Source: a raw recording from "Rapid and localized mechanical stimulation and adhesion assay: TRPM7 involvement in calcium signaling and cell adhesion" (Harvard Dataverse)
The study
The authors vibrate a glass probe on a soft gel beside single human umbilical vein endothelial cells (HUVECs) and record intracellular calcium. One series varies the gel coating (full fibronectin, low fibronectin, none); another compares TRPM7 siRNA with non-targeting siRNA.

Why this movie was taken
It is one of many single-field recordings in the coating series. The file label FN is read as the low-fibronectin condition: 20 kPa polyacrylamide with 5% of the normal fibronectin, no crosslinker, no siRNA, 37 C. Left: DIC. Right: the same field as the YPet/ECFP ratio of the Cameleon calcium sensor (higher ratio = more calcium), log colour scale: blue <=1.5, cyan 2.0, green 2.7, yellow 3.7, red >=5. Brightness follows sensor fluorescence; colour in dim areas is unreliable. 40x widefield; pixel size not recorded (about 0.4 µm, inferred). 15 unevenly spaced frames at 0, 23, 53, 83, 113, 143, 231, 236, 241, 248, 256, 265, 295, 325 and 355 s. The stimulus (about 207 Hz, probe about 6 µm from the cell edge, then lifted) fell in the pause between frames 6 and 7; it is not filmed and the probe position is not logged. Channels smoothed, background-subtracted and aligned; no bleach or drift correction.

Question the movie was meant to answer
Does the calcium ratio in a cell on a low-fibronectin gel differ before and after local vibration and, if so, where and for how long?

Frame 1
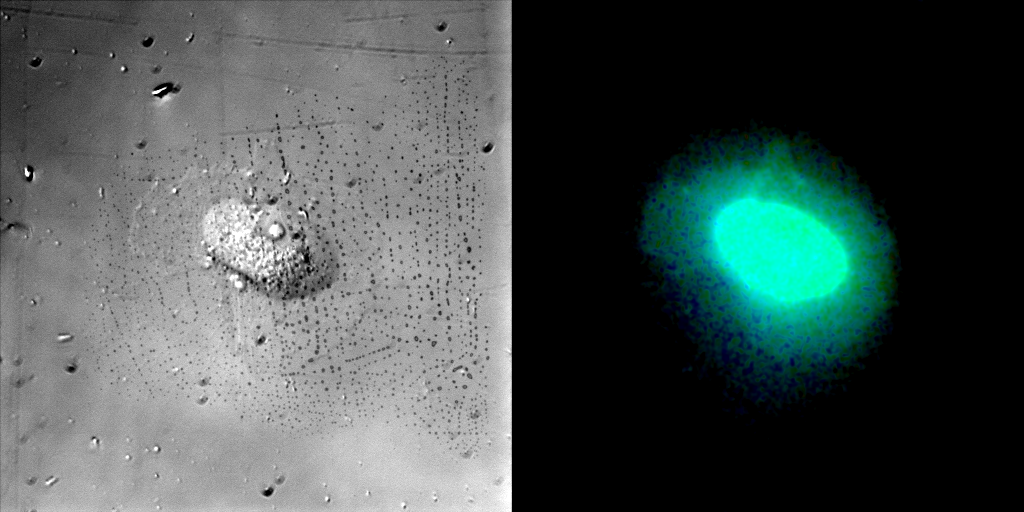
A single human endothelial cell sits on a soft gel carrying little fibronectin, so its integrins should have few ligands through which to grip the gel and sense its movement. It has nevertheless spread: a thick, granular oval body, with small rounded protrusions or vesicles at its margin, is surrounded by a thin lamella. A faint wavy ridge well beyond the body on one flank marks the lamella's edge and coincides with the limit of the dim sensor signal.

Endothelial cells normally keep cytosolic calcium near 100 nM by pumping it out across the plasma membrane and into the ER. In HUVECs on vibrated gels, chelating extracellular calcium abolished most responses, and blocking ER stores left mainly local ones, so entry seems to come first and ER release to spread it [PMC3203865]. The Cameleon reports this because calcium-bound calmodulin folds onto its partner peptide, bringing ECFP and YPet together and raising FRET. The experiment asks whether gel vibration still raises calcium when adhesion is sparse.

For now the cell appears to be at rest: the ratio is low and nearly even across the body, slightly above 2, with no hot spot or gradient to suggest local entry or a wave. Without calibration, this is a baseline rather than a concentration. Out-of-focus light from the thick body overlaps the thin lamella, so the lamella's mottled ratio can be read only as broad averages.

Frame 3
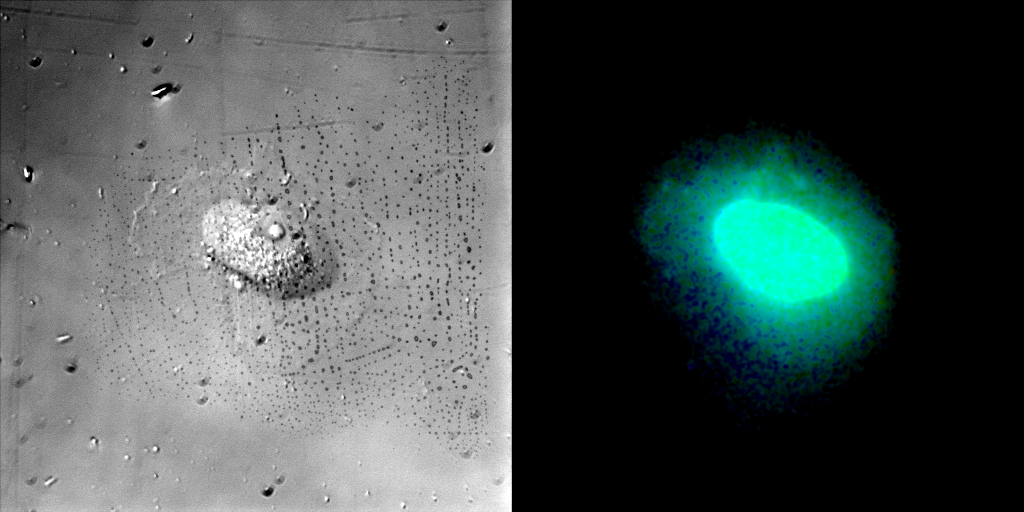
The resting cell keeps its cytosolic calcium steady: over roughly 50 s the Cameleon ratio across the thick body stays slightly above 2, with no wave or local rise. Extrusion and ER uptake are probably balancing any leak, so this gives a stable baseline before vibration.

The cell's outer edge, however, is active. A thin, wavy ridge well beyond the body, on its left flank, becomes more distinct, and fainter arcs now mark the opposite side. This is probably a lamella margin folding into ruffles as Arp2/3-driven actin assembly lifts poorly anchored membrane, although a slight focus change could also sharpen the edge.

These arcs roughly coincide with the limits of the dim sensor signal on both flanks, which supports a thin lamella around a tall central body, with some out-of-focus light added. The cell therefore has considerable contact with the gel despite the sparse fibronectin. The lamella's ratio, averaged over broad regions, also stays flat.

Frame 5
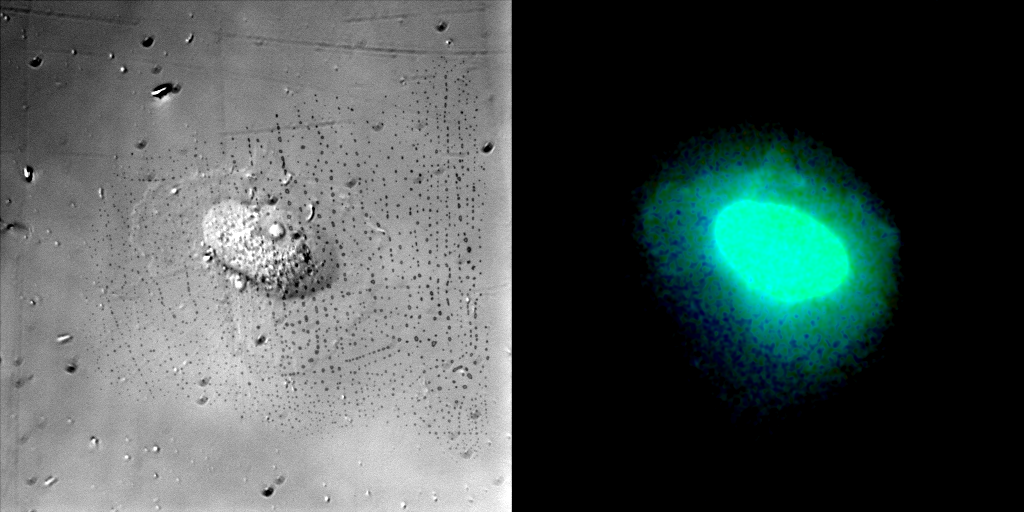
The cell still holds its resting calcium. The Cameleon ratio across the thick body stays slightly above 2 with no local rise or wave, so the baseline now covers nearly two minutes (by the recorded times, this interval runs from 53 to 113 s). The probe has not yet acted, and ruffling alone does not produce a detectable calcium rise in the body.

The margin keeps remodelling. On the left flank, the sharp, wavy ridge softens into a broader, grainy arc, while short curved folds stand out more on the opposite side, one near the body and others farther out. Probably ruffles that failed to anchor are folding back or flattening as actin assembly continues elsewhere, as expected where integrin ligand is sparse; slight refocusing remains possible.

The outer folds contain cytoplasm: small patches of sensor brighten where they form. A wedge of sensor-filled cytoplasm beside the body's upper flank, present since the start, instead dims slightly at its outer part. Structure this fine supports real lamella, since out-of-focus light would be smooth.

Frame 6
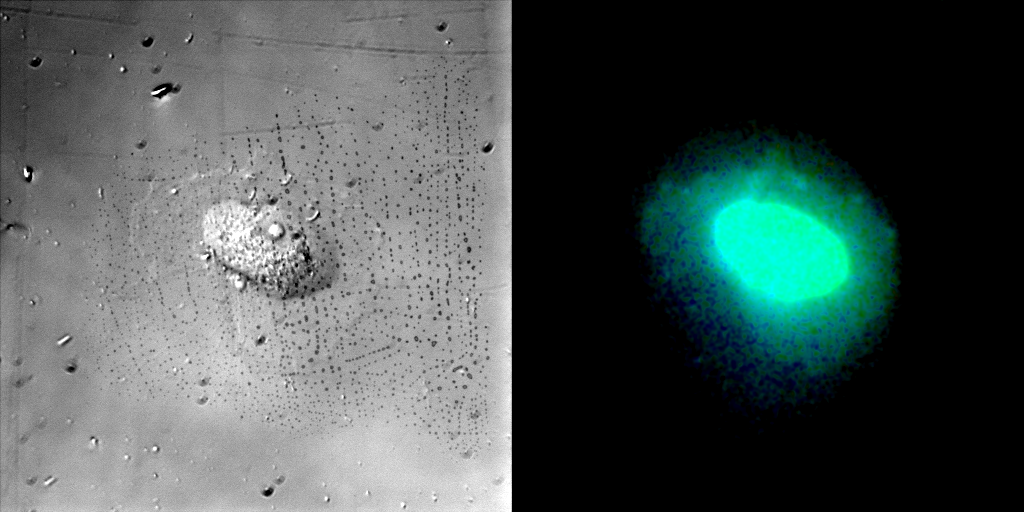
The cell reaches the end of its baseline with calcium control unchanged. This is the last frame before the unfilmed vibration (143 s by the recorded times), and the Cameleon ratio across the thick body is still slightly above 2. The faint side-to-side difference within the body has been there throughout and is too small to treat as a calcium gradient. Any clear rise after the pause can be judged against six steady frames, although spontaneous calcium spikes between frames could have been missed.

The lamella continues to turn over its folds. The curved fold near the body opens into a shallower cup, while the outer fold on that flank shortens and the arc on the opposite side fades, probably as ruffles collapse and their actin disassembles. A small patch at the outer folds brightens further, probably local thickening, since brightness follows the amount of sensor rather than calcium.

This flank is also spreading. Its sensor-filled margin has moved outward by about 1.5 µm since the start, while the opposite edge has stayed in place, so net protrusion was under way before any vibration. Sparse ligand has slowed or destabilised the lamella at most, without stopping it.

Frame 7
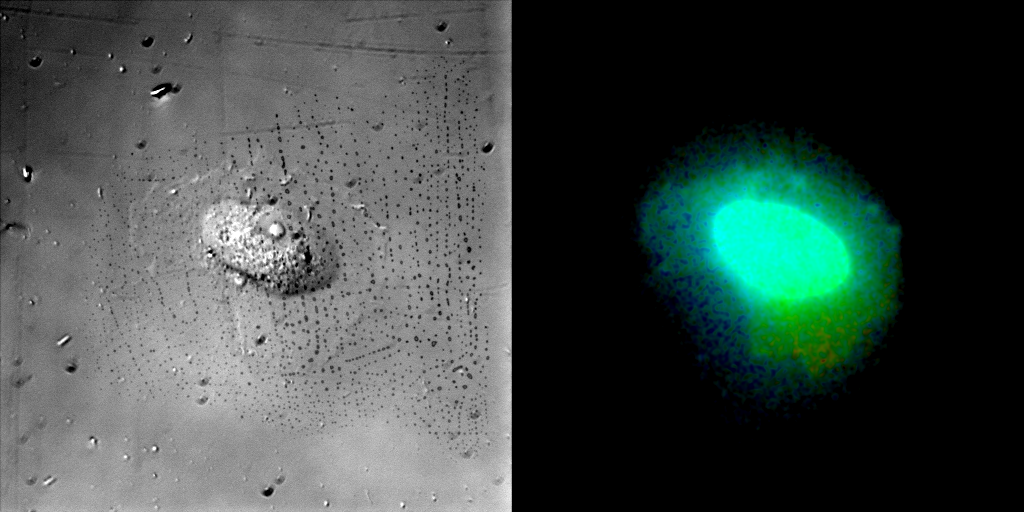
The cell now has raised calcium in one sector of its lamella, while most of the body stays near baseline. This is the first view after the unfilmed vibration (231 s by the recorded times). The Cameleon ratio beside the body's lower flank has climbed from about 2.1 to an average near 2.6, reaching about 3 toward the outer part and fading round toward the adjoining right flank. The raised area is about a sixth of the cell's outline, and no baseline frame shows anything similar. Haze from the body dilutes the signal, so the true rise in this thin lamella is probably larger.

Calcium probably entered here through mechanosensitive channels, possibly TRPM7, since thin lamella has much membrane per volume. The adjacent body edge rises only slightly, suggesting that buffers, pumps and the body's larger volume limit spread. In HUVECs on fully coated gels, responses stayed mainly local when ER stores or phospholipase C were blocked [PMC3203865], so entry without strong ER amplification would fit. Sparse fibronectin therefore need not abolish a response. However, the 88 s gap hides the onset and any earlier wave, the probe position is unknown, and a spontaneous local rise remains possible.

The margin has also remodelled during the gap. Folds on the right flank sharpen as that edge advances by another 1-1.5 µm, and the ridge and corner bounding the raised sector become more distinct.

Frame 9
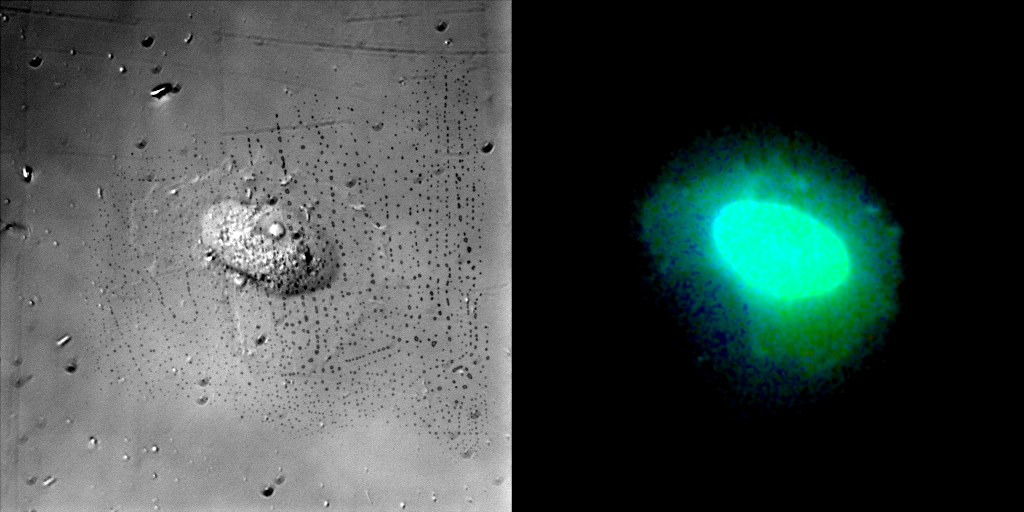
The cell is clearing the calcium rise from its lamella. By the recorded times this interval spans only 10 s (231 to 241 s), and the average ratio in the lower-flank sector falls from about 2.6 to 2.35, losing half of its excess, with most of the drop in the first 5 s. The outer part, which was highest, falls furthest, while the adjacent body edge loses about two-thirds of its small excess. No secondary rise appears in the body, so there is no sign of a regenerative, ER-driven wave during this decline.

Calcium entry has probably fallen below removal by plasma-membrane and ER pumps, with diffusion into the larger body helping. The sensor should add little delay, since Cameleons studied elsewhere decay with time constants of about 0.7 s, or about 4 s for a very high-affinity form [PMC4235368]. Decay this soon after the pause favours a transient over a sustained leak, although its peak may have been missed.

The sector's sharp left border follows a DIC ridge, probably the lamella edge, so anatomy probably limits calcium there as well as buffering and pumping.

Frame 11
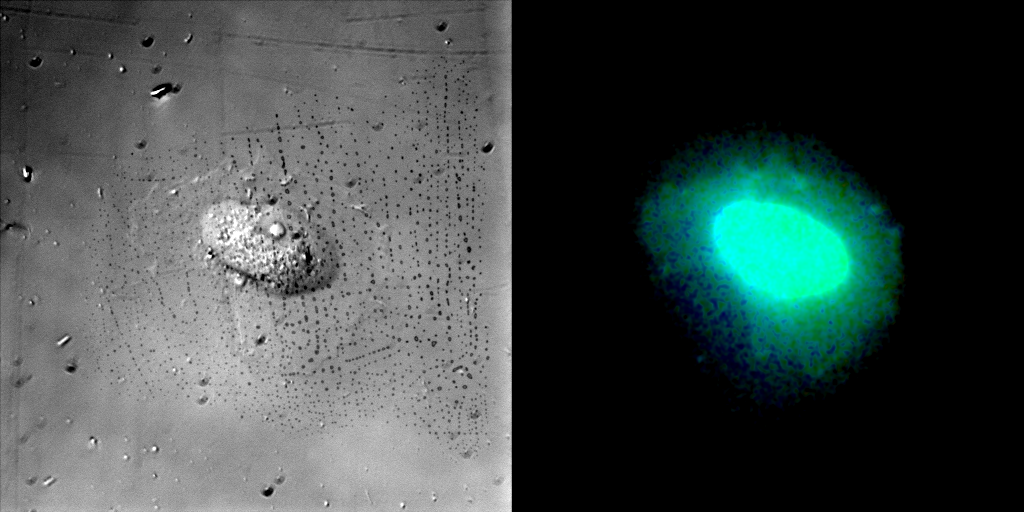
The cell has nearly finished clearing calcium from its lower-flank lamella. By the recorded times (241 to 256 s), the sector's average Cameleon ratio falls from about 2.35 to 2.14, with most of the drop by 248 s, leaving about an eighth of the first-seen excess spread across the sector. Since the first view after the pause, the excess has roughly halved every 8-9 s. That is expected when pumps, and diffusion into the body, remove calcium in proportion to a shrinking excess after entry has largely stopped.

The calcium excess fades in place: neither the body nor the opposite lamella shows a matching rise, so a local transient still fits better than a travelling wave. Recovery within about 25 s of filming also argues against a lasting membrane tear or strong sustained store-operated entry, though a small wound that resealed remains possible. The body keeps its shape in DIC over these 15 s, with no visible contraction or retraction; a mechanical response during the unfilmed onset cannot be excluded.

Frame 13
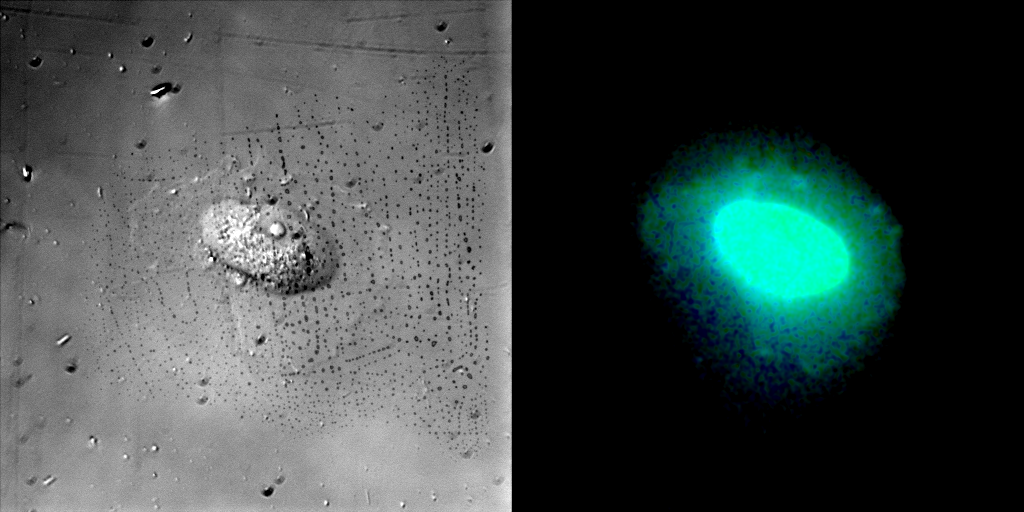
The cell clears the last measurable calcium excess from its lower-flank lamella. By the recorded times (256 to 295 s), a small residue holds at a ratio near 2.15 until 265 s, then is gone by 295 s, when the sector is back within its baseline range near 2.1. The body stays slightly above 2, so the calcium removed from the lamella causes no detectable rise there. Residual entry or return of calcium from local buffers could sustain this tail; sensor release alone is probably too fast to do so.

The sector shows no second rise, and so no sign of repeated entry or store-driven oscillation, though a brief spike could fall within the last 30 s gap. The filmed part of the response therefore lasted between 34 and 64 s; its start remains hidden.

Ruffling continues. The fold beside the body's upper flank curls into a hook by 265 s and shortens by 295 s, while a small new fold appears on the outer margin of the sector that had responded. Both probably reflect ongoing actin turnover; whether the earlier calcium rise helped the second one form cannot be told.

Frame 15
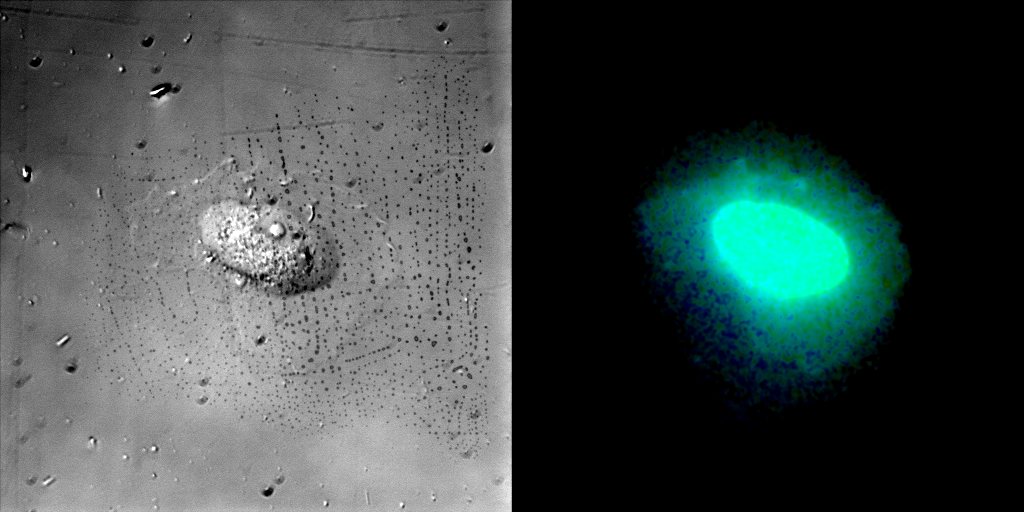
The cell is back at resting calcium and stays there. By the recorded times (295 to 355 s), the Cameleon ratio in the lower-flank sector remains at its pre-vibration level, about 2.1, and the body stays slightly above 2. Pumps have probably restored the balance with leak. With no second rise in the three frames spanning this minute, there is no sign of sustained entry or oscillation, though brief spikes between frames could be missed.

The lamella keeps ruffling and spreading. A fold on the upper-left margin sharpens and fills with sensor by 325 s, and a bright curved fold stands out beside the body's upper flank by 355 s. The right margin bulges outward by another 1-1.5 µm, bringing its advance since the start to about 4 µm. Ruffling and protrusion both preceded the vibration, so they do not require this calcium rise, but one cell cannot show whether the transient altered them.

For this cell, calcium was higher after vibration than before, but only in one lamellar sector and its bordering body edge, and for 34 to 64 s of filming. The unfilmed onset and unlogged probe leave the cause, the peak and TRPM7's role unproven.

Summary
This endothelial cell has a thick central body and a thin, ruffling lamella. At rest, pumps probably balance calcium leak: from 0 to 143 s, the body's Cameleon ratio stayed slightly above 2, with no wave or local spike. Meanwhile lamellar folds appeared, shifted and faded, probably through actin turnover with sparse adhesion, and one margin crept outward.

The vibration was not filmed. At 231 s, the first view afterwards, one lamellar sector beside the body's lower flank had risen from about 2.1 to an average of 2.6, and about 3 at its highest, while most of the body stayed near baseline. Calcium probably entered through mechanosensitive channels, then was removed by pumps and diluted into the body. The sector fell to about 2.35 by 241 s and 2.14 by 256 s, held there at 265 s, and was back at baseline by 295 s, where it stayed to 355 s. The overall decay time constant was about 13 s. Ruffling and spreading continued throughout, and no marked contraction followed. The response was therefore local and brief, with no sign of a cell-wide, ER-driven wave in the filmed period.

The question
Partly answered. For this cell the ratio did differ: it was higher after vibration, in the lower-flank lamella and only slightly at the adjacent body edge. The evidence is the contrast between the six baseline frames (0-143 s) and the frame at 231 s, followed by decay at 236-265 s and baseline values at 295-355 s. The filmed excess lasted at least 34 s and less than 64 s.

The 88 s gap hides the onset, peak and any earlier wave. Without a logged probe position or a sham pause, cause cannot be proven, since a spontaneous transient could look the same. Four other recordings make chance less likely: none showed a comparable local rise before its pause, while one other low-fibronectin cell and one fully coated cell showed large lamellar rises in the first frame after it. But another low-fibronectin cell showed no such rise, and an uncoated cell only a small, brief one, so cells vary. One cell cannot show how fibronectin density or TRPM7 affects the response.

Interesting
1. The calcium-rich sector ends sharply on its left, along a DIC ridge that was present before vibration and became more distinct across the pause. They coincide closely; the ridge may be a lamella edge, or a fold restricting diffusion. A membrane dye with fast confocal imaging, or photobleaching across the ridge, could show whether cytoplasm is continuous there.

2. The body barely responds beside a raised lamella. Buffering and volume could explain this, but widefield imaging might also dilute a thin rise beneath a thick body. In HUVECs on fully coated gels, blocking ER stores or phospholipase C turned mostly global responses into mainly local ones [PMC3203865], so weak ER recruitment is another possibility. TIRF or confocal imaging with a membrane-targeted sensor, with and without thapsigargin, would separate shallow entry from absent ER release.

3. The lamella on the right flank extends outward by about 4 µm (using the inferred scale) between 0 and 355 s, while the opposite edge and body centre stay nearly fixed. About 1.5 µm of this came before vibration, so the spreading did not need it; drift is unlikely, though focus may contribute. After the pause, sensor-filled folds also appear at the outer margin of the sector that responded, where little was visible before. Whether calcium promoted them is open. Longer recordings with a membrane marker and unstimulated controls could test this.

